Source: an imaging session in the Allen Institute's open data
# Inhibition in the visual cortex of a mouse that stopped working

Thirty-two minutes into an hour of training, a mouse gave up. She had been licking for water whenever a picture changed, and now she let almost every change pass. The inhibitory neurons of her primary visual cortex (V1) went on marking each change nearly as strongly as before.

They were far more sensitive to whether her body was still. Four cells in five became more active around twitches that typically moved the running wheel by less than a millimetre. When she sat motionless, the network often answered one picture twice, with a second burst 0.3 s after the picture had gone. The cells also responded less to pictures seen a minute or two earlier, and during repeats nearly half of them favoured the same one of the eight pictures.

## The circuit and the experiment

Cortical inhibition comes from several families of cells. Parvalbumin (PV) cells inhibit the bodies of excitatory neurons, and somatostatin (SST) cells inhibit their dendrites. VIP cells mainly inhibit other inhibitory cells. Layer 1, just under the surface, has its own inhibitory cells, set among axons from the thalamus and other cortical areas. The mixture shifts with depth, from layer 1 and VIP cells near the top towards PV and SST cells below.

In this three-month-old female, inhibitory cells of all families carried the calcium indicator jGCaMP8s, so the families cannot be told apart. The session followed 515 cells in a column of V1 400 µm wide, at eight depths from 40 to 312 µm, about 11 times a second. Activity is given as the percentage change in a cell's fluorescence (% ΔF/F).

The mouse was at the first training stage that uses natural images. One of eight images flashed for 0.25 s every 0.75 s, with grey in between. After an unpredictable number of repeats it changed, and a prompt lick earned water. The hour held 4,803 flashes and 254 changes.

While working, she caught 63 of 80 test changes, but she was impulsive and also licked at 25% of comparable repeats. After quitting she caught 3 of 155 and ignored 10 of 14 free drops of water, so she was probably sated. She fidgeted but hardly ran, advancing only 4 m in the hour.

All measurements below come from this one session. Work by others is marked as such, and the mechanisms are interpretations.

## 1. A twitch comes with as much activity as a repeated picture

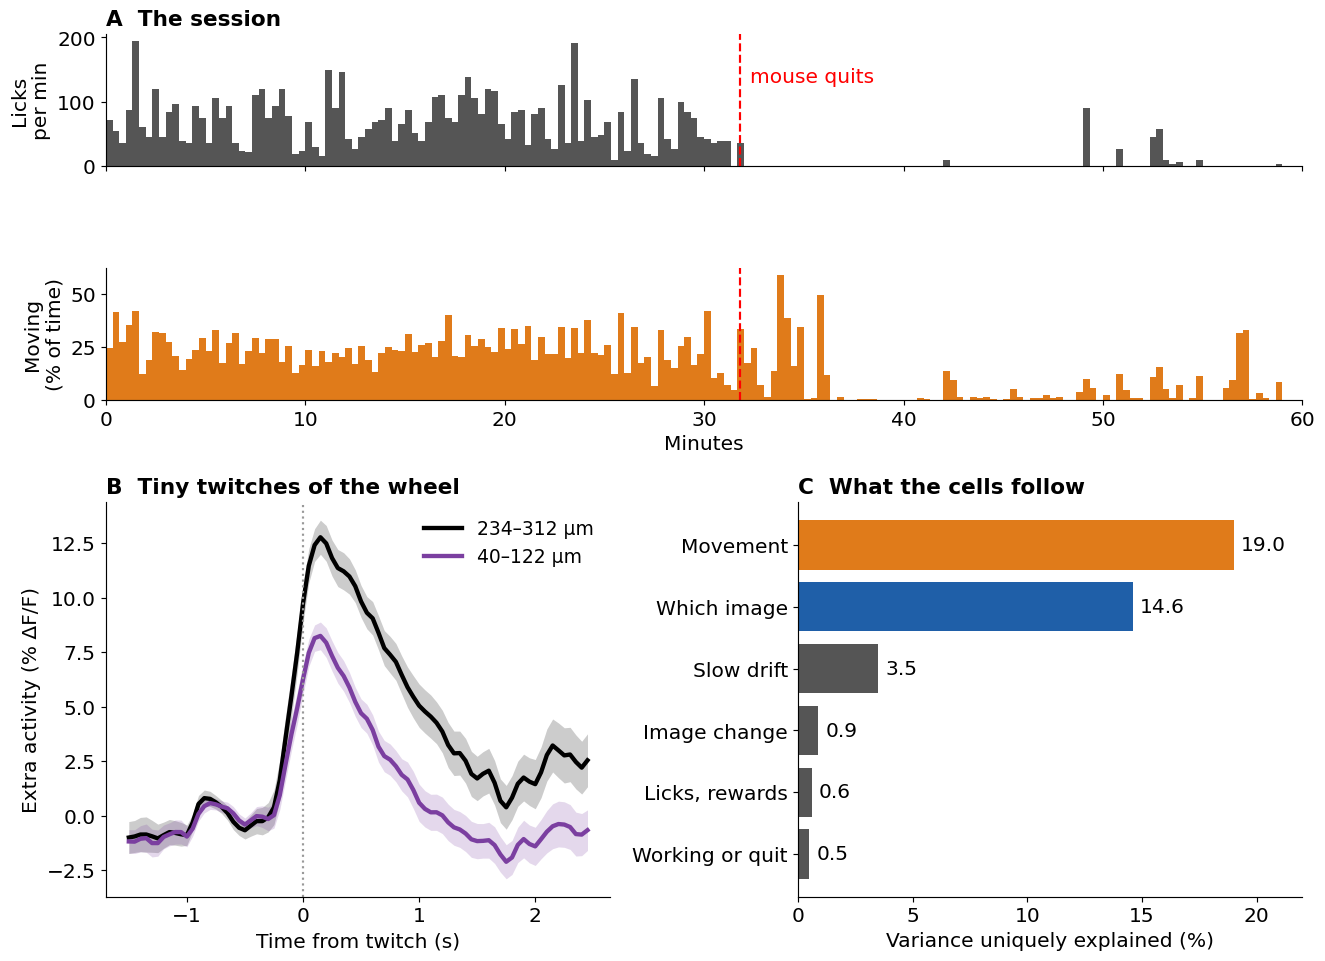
Quitting changed the body as well as the licking (panel A). The wheel moved faster than 1 cm/s for 24% of the working period and 6% of the remainder. The quiet half contained 75 isolated twitches, away from licks and image changes, that shifted the wheel by a median of about 0.6 mm.

Around these twitches, 83% of the cells were excited and 2% suppressed. Mean activity rose by 9.4% ΔF/F, compared with 6.7% for a repeated image in the same period. Randomly chosen still moments never averaged more than 2.6%. The rise began 0.1–0.2 s before the wheel moved and had halved by 0.75 s after (panel B). It was nearly twice as large in the deepest cells as in layer 1, at 12.6% against 6.7%.

Movement of the brain under the microscope is an unlikely cause, since it should dim many cells as well as brighten them. Glow from the surrounding mesh of axons and dendrites, the neuropil, is not enough either. With that glow fully subtracted, 66% of cells were still excited.

Over the whole hour, movement alone accounted for 19% of the flash-to-flash variance in the average cell's activity level, and image identity for 15% (panel C). Licks and rewards added 0.6%. Whether the mouse was working added 0.5% beyond slow drift, from which it is hard to separate.

Other work has shown that running excites VIP, SST and PV cells alike during visual stimulation (Pakan et al., 2016). Here broad recruitment came with a tiny fraction of a step. The cells led the wheel, and bigger twitches brought no bigger response. The twitch is therefore probably the visible part of a brief arousal, or of a larger movement of the face and eyes, that reaches V1 through neuromodulatory and long-range inputs.

## 2. In stillness, the network answers twice

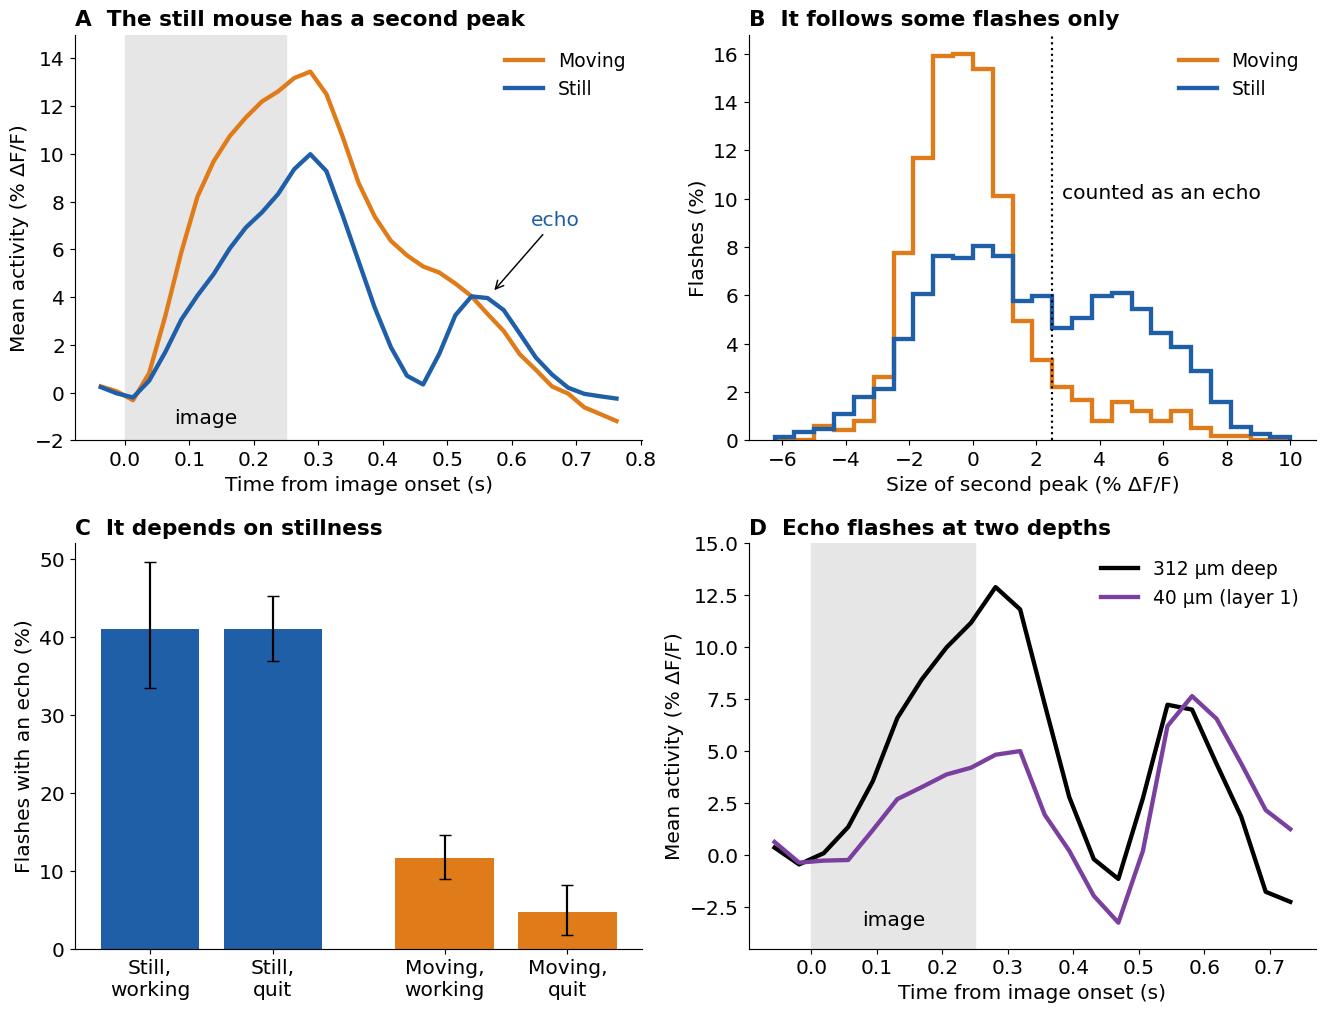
The cells began to respond about 50 ms after an image appeared and peaked at 0.29 s. In the moving mouse, activity then declined smoothly. When the wheel was still and she was not licking, it fell steeply to a trough at 0.46 s and rose to a second peak at about 0.55 s, while the screen was grey (panel A). I call this second peak the echo.

The echo tended either to happen or to fail. Its sizes formed two overlapping groups, one near zero and one near 5% ΔF/F (panel B). It followed 41% of 1,456 repeated flashes in stillness and 10% of 1,138 during movement. In stillness the rate was 41% both before and after the mouse quit (panel C). A pause between fidgets was enough to bring it out in a working animal.

The whole column took part. Echo size in the upper planes tracked that in the lower planes from flash to flash (r = 0.86). Across echoes detected in one set of planes, 92% of cells in the other planes showed it too. With the neuropil fully subtracted, 72% of cells showed it. The wheel was equally motionless on flashes with and without an echo.

The echo reached all depths about equally, although the first response did not (panel D). On echo flashes, the deepest cells peaked at 12.9% ΔF/F for the image and 7.2% for the echo. Layer 1 cells peaked at 5.0% and then 7.6%, higher after the picture than during it.

Some images triggered echoes more readily than others, with rates from 22% to 62%. Yet the echo was a blurred copy of the picture. The pattern of rises across cells identified the image 85% of the time at the first peak and 53% at the echo, where the fading first response probably helps (chance is 12.5%).

The echo was timed from the picture's end. About one flash in eight was 17 ms shorter or longer than usual. The echo came about 19 ms earlier after the short flashes and 22 ms later after the long ones, while the start of the first response barely moved.

The two peaks lie about a quarter of a second apart, which corresponds to nearly 4 Hz. Visual stimuli are known to evoke a 3–5 Hz oscillation in mouse V1 (Einstein et al., 2017), and this rhythm has been tied to the visual thalamus (Nestvogel and McCormick, 2022). My guess is that the picture's disappearance sets off one cycle of it: a shared silence followed by a rebound, which movement or arousal usually prevents. A slow visual response to the disappearance would fit the timing too.

That rhythm is reported to reduce visual responsiveness, but echoes did not mark lapses here. While working, the mouse caught 27 of 29 changes that came straight after an echo, and 36 of the 51 others.

## 3. The change signal outlasts the will to use it

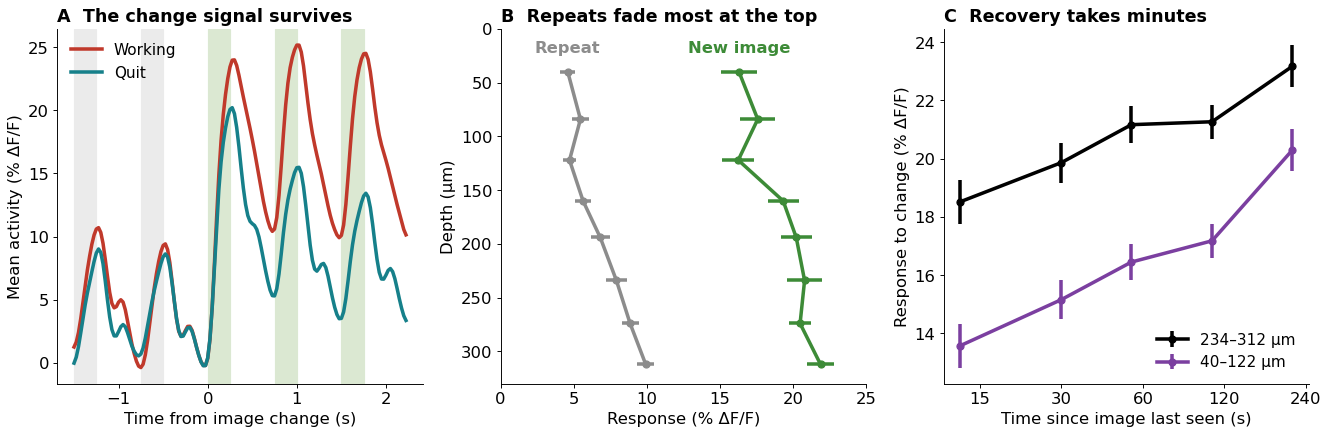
A changed image drove the cells much harder than a repeat (panel A). While the mouse worked, the response was 21.5% ΔF/F against 7.8% for the preceding flash, a ratio of 2.8. On ignored changes after she quit, it was 18.5% against 6.7%, a ratio of 2.7. About 90% of cells showed the enhancement in each half. It persisted on 87 changes with no movement, lick or reward.

Quitting did shrink the change response by 14% (95% interval, 8–19%), though lost movement or slow drift in the recording could explain that. The pattern across cells held. A readout of change versus repeat, fitted to the working period, was 88% correct after she quit. The halves differed mainly over the following seconds, when the working mouse moved and drank and the cells stayed active.

Her errors while working were mostly not errors of this signal. The cells showed the pattern typical of a change on 15 of the 17 changes she missed, although their response was somewhat smaller than on hits (19% against 22% ΔF/F). They showed that pattern on roughly a quarter, at most, of 193 repeats at which she wrongly licked. Those repeats did evoke more than repeats she let pass (12% against 7% ΔF/F), perhaps because she was already starting to move.

The likely source of the change signal is adaptation to the repeated image, from which a new image escapes. It acts fast: after quitting, about four-fifths of the extra response was gone by the second flash. The choice to act on the signal is probably made beyond these cells.

## 4. Upper cells favour the new, and deeper cells keep reporting the old

Repetition did not affect all depths equally (panel B). From 40 to 312 µm, the response to a new image grew modestly, from 16% to 22% ΔF/F. The response to a repeat more than doubled, from 4.6% to 9.9%. A change thus added about 12 points at every depth, but was worth about 3.5 repeats in layer 1 and 2.2 at the bottom of the column. The ratio stayed near its top value down to 160 µm and fell steadily below that.

The same gradient appeared in both halves of the session. It belonged to the cell bodies more than to their surroundings, because full subtraction of the neuropil steepened it, to 5.5 at the top and 2.3 at the bottom. Part of it came from the echo, whose tail can mask the next response in upper cells: after flashes with no echo, the ratio ran only from 2.9 to 1.9.

A plausible reason for the rest is that the deepest cells, near layer 4, include many PV cells with dependable input from the thalamus and layer 4. Upper cells may receive the image through more synapses, each of which can adapt.

One expected kind of response was scarce. In well-trained mice, VIP cells are suppressed by familiar images and ramp up between flashes, whereas novel images excite them (Garrett et al., 2020). Here repeats excited 97% of cells, and only six cells combined suppression with ramping. Neuropil may hide others: with it fully subtracted, 84% were excited and 43 cells (8%) showed the combination, most in the upper three planes. The images may also not yet have become fully familiar.

## 5. The circuit remembers a picture for minutes

The response to a change depended on when the incoming image had last been shown (panel C). An image that returned within 20 s evoked 16.8% ΔF/F. One that had been absent for more than 160 s evoked 22.1%, about a third more. These values allow for the identities of the old and new images, movement, prior activity and time in the session.

Across 247 changes, each doubling of the absence added 1.1 percentage points (standard error 0.2), a slope that none of 2,000 shuffles reached. The response was still growing among absences longer than a minute, so the trace survived the showing of several other images. The slope was almost the same while the mouse worked, after she quit, and when she was motionless. The wait until the image's next appearance, which the cells could not know, had no effect.

From the shortest absences to the longest, the response grew by 50% in the upper three planes and 25% in the lower three. This difference between depths was clear while she worked and uncertain afterwards.

Simple fatigue of a cell's favourite inputs predicts the most recovery for the images that drive it best. That is not what happened. Cells gained about 1.2 points per doubling for their two best images and their two worst alike, although the best drove them about twice as hard. My guess is that the memory lies in image-selective excitatory neurons or their synapses, and that inhibitory cells pool it into a general signal of how fresh the picture is. Elapsed time and the number of intervening images were too closely linked to say firmly which one erases it.

## 6. During repeats, one picture holds nearly half of the cells

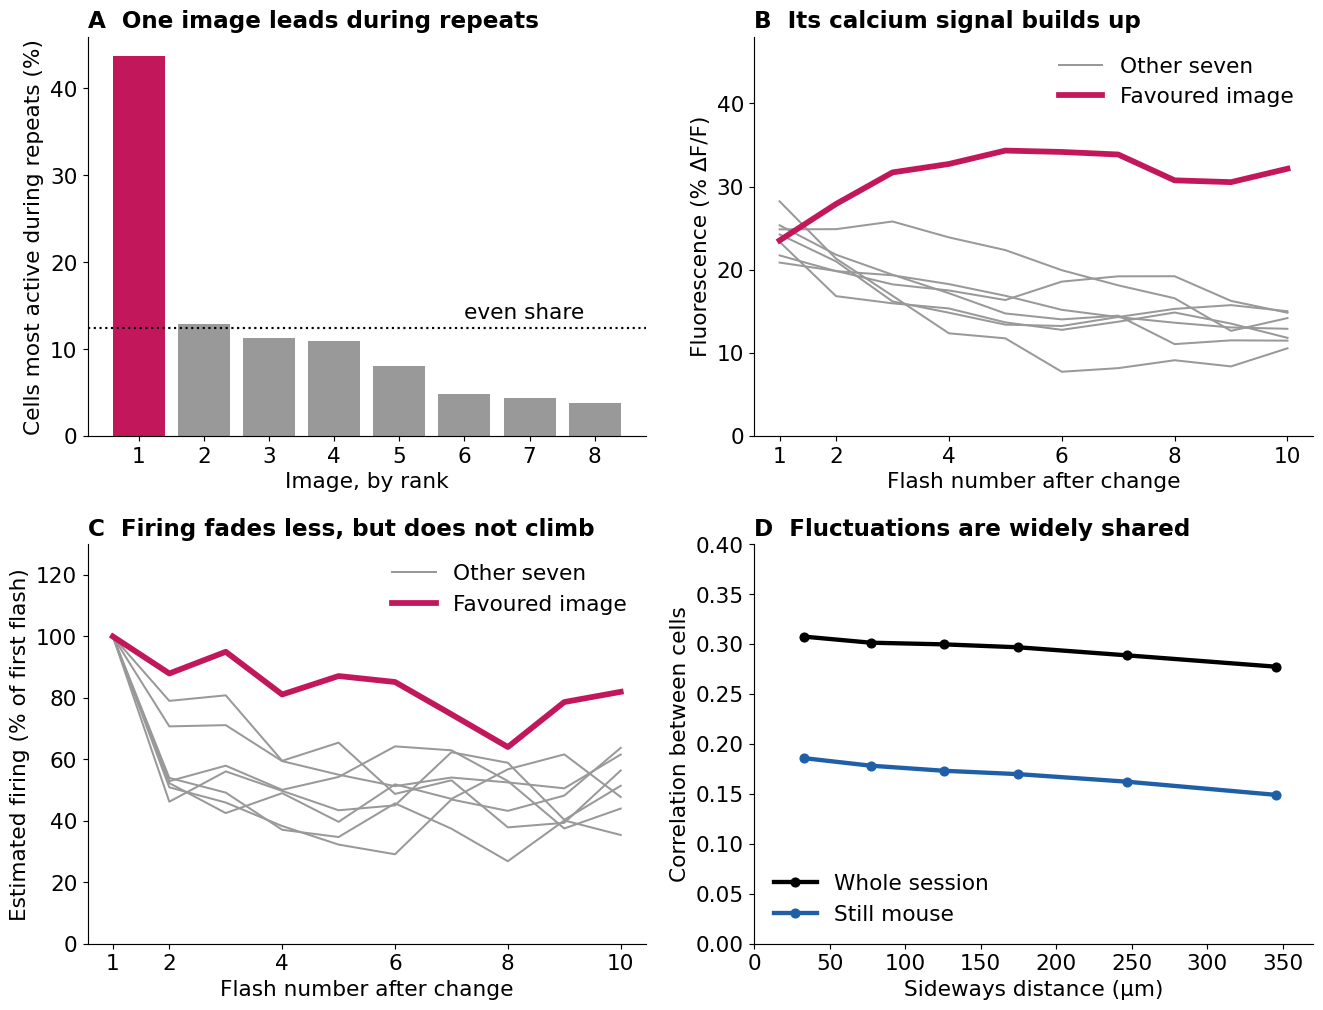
The cells were far from indifferent to content. Activity differed between images in 94% of them. The population pattern from the working period identified the image on 96% of flashes after quitting.

Preferences were lopsided, however. During runs of repeats, 44% of cells had their highest mean activity for the same image, against 13% for the runner-up (panel A). Its share was 32% while the mouse worked and 47% afterwards. Overall it was 39–52% at every depth and 41% after full neuropil subtraction. The mouse moved no more during this image and detected it no better than the others.

The image won by lasting. Only 10% of cells gave it their largest first-flash response, and judged by the rise at each repeat it came second. Cells that favoured it during work were tested again after quitting (panel B). They started at 24% ΔF/F, much as for any other image, and climbed to 34% by the fifth flash. For each of the other seven images, their activity fell. The climb is probably accumulating calcium. Firing estimated from the fluorescence fell by about a fifth for the favoured image and by about half for the others (panel C).

The end of the session offered a clue. When the flashes stopped, these cells rose to 35% ΔF/F on the blank screen, close to the 33% for their favoured image and well above the 15% for the others. The whole population's blank-screen pattern resembled its pattern for that image (r = 0.47). However, this was a single 16-second episode, the best stretch of other images matched about as well, and the blank period before the task showed no resemblance (r = −0.02).

VIP cells are known to prefer low contrast and to be suppressed by high contrast (Millman et al., 2020). My guess is that this picture placed a low-contrast patch over the part of the visual field served by this column, releasing cells that stronger patterns hold down. The patch cannot have been blank, since each flash still excited these cells, and they are probably too many to be all VIP cells. The pictures themselves were not available to check this.

## 7. Shared fluctuations span the column

With the average image responses set aside, 90% of cell pairs still rose and fell together, with a mean correlation of 0.31. One shared fluctuation carried 37% of this remaining variance.

Distance mattered little (panel D). Cells in different planes correlated at 0.31 when less than 50 µm apart sideways and at 0.28 when more than 300 µm apart. Depth mattered slightly more: the correlation was 0.33 between neighbouring planes and 0.27 between planes more than 210 µm apart. Similarity of image preference was low and almost as flat, at 0.15 for near pairs and 0.12 for distant ones.

Some of this structure persisted without pictures. In the 39 s of blank screen before and after the task, the pairs that fluctuated together tended to be those that did so during the task (r = 0.38, against less than 0.06 for shuffled cells). Blank-screen coupling was only weakly related to shared image preference (r = 0.13).

The likely cause is common input that spreads wider than the imaged column, above all the movement-related drive. In the still mouse, the mean correlation fell to 0.17. Leftover neuropil signal probably contributes too, since subtracting it fully lowered the whole-session value to 0.21.

## What this circuit appears to do

In this mouse, inhibition in upper V1 combined three things: which picture was present, how recently it had been seen, and whether the body was stirring. Depth set the balance, with upper cells weighted towards fresh images and deeper cells towards steady visual drive and brief movements. Stillness often added a second burst, timed from the picture's end.

The change signal and the echo depended little on willingness to work once movement was accounted for. That conclusion rests on one transition in one animal, with no record of the pupil or of excitatory cells. The pattern of activity also drifted through the hour, even in stillness, and a slow effect of motivation could hide within that drift.

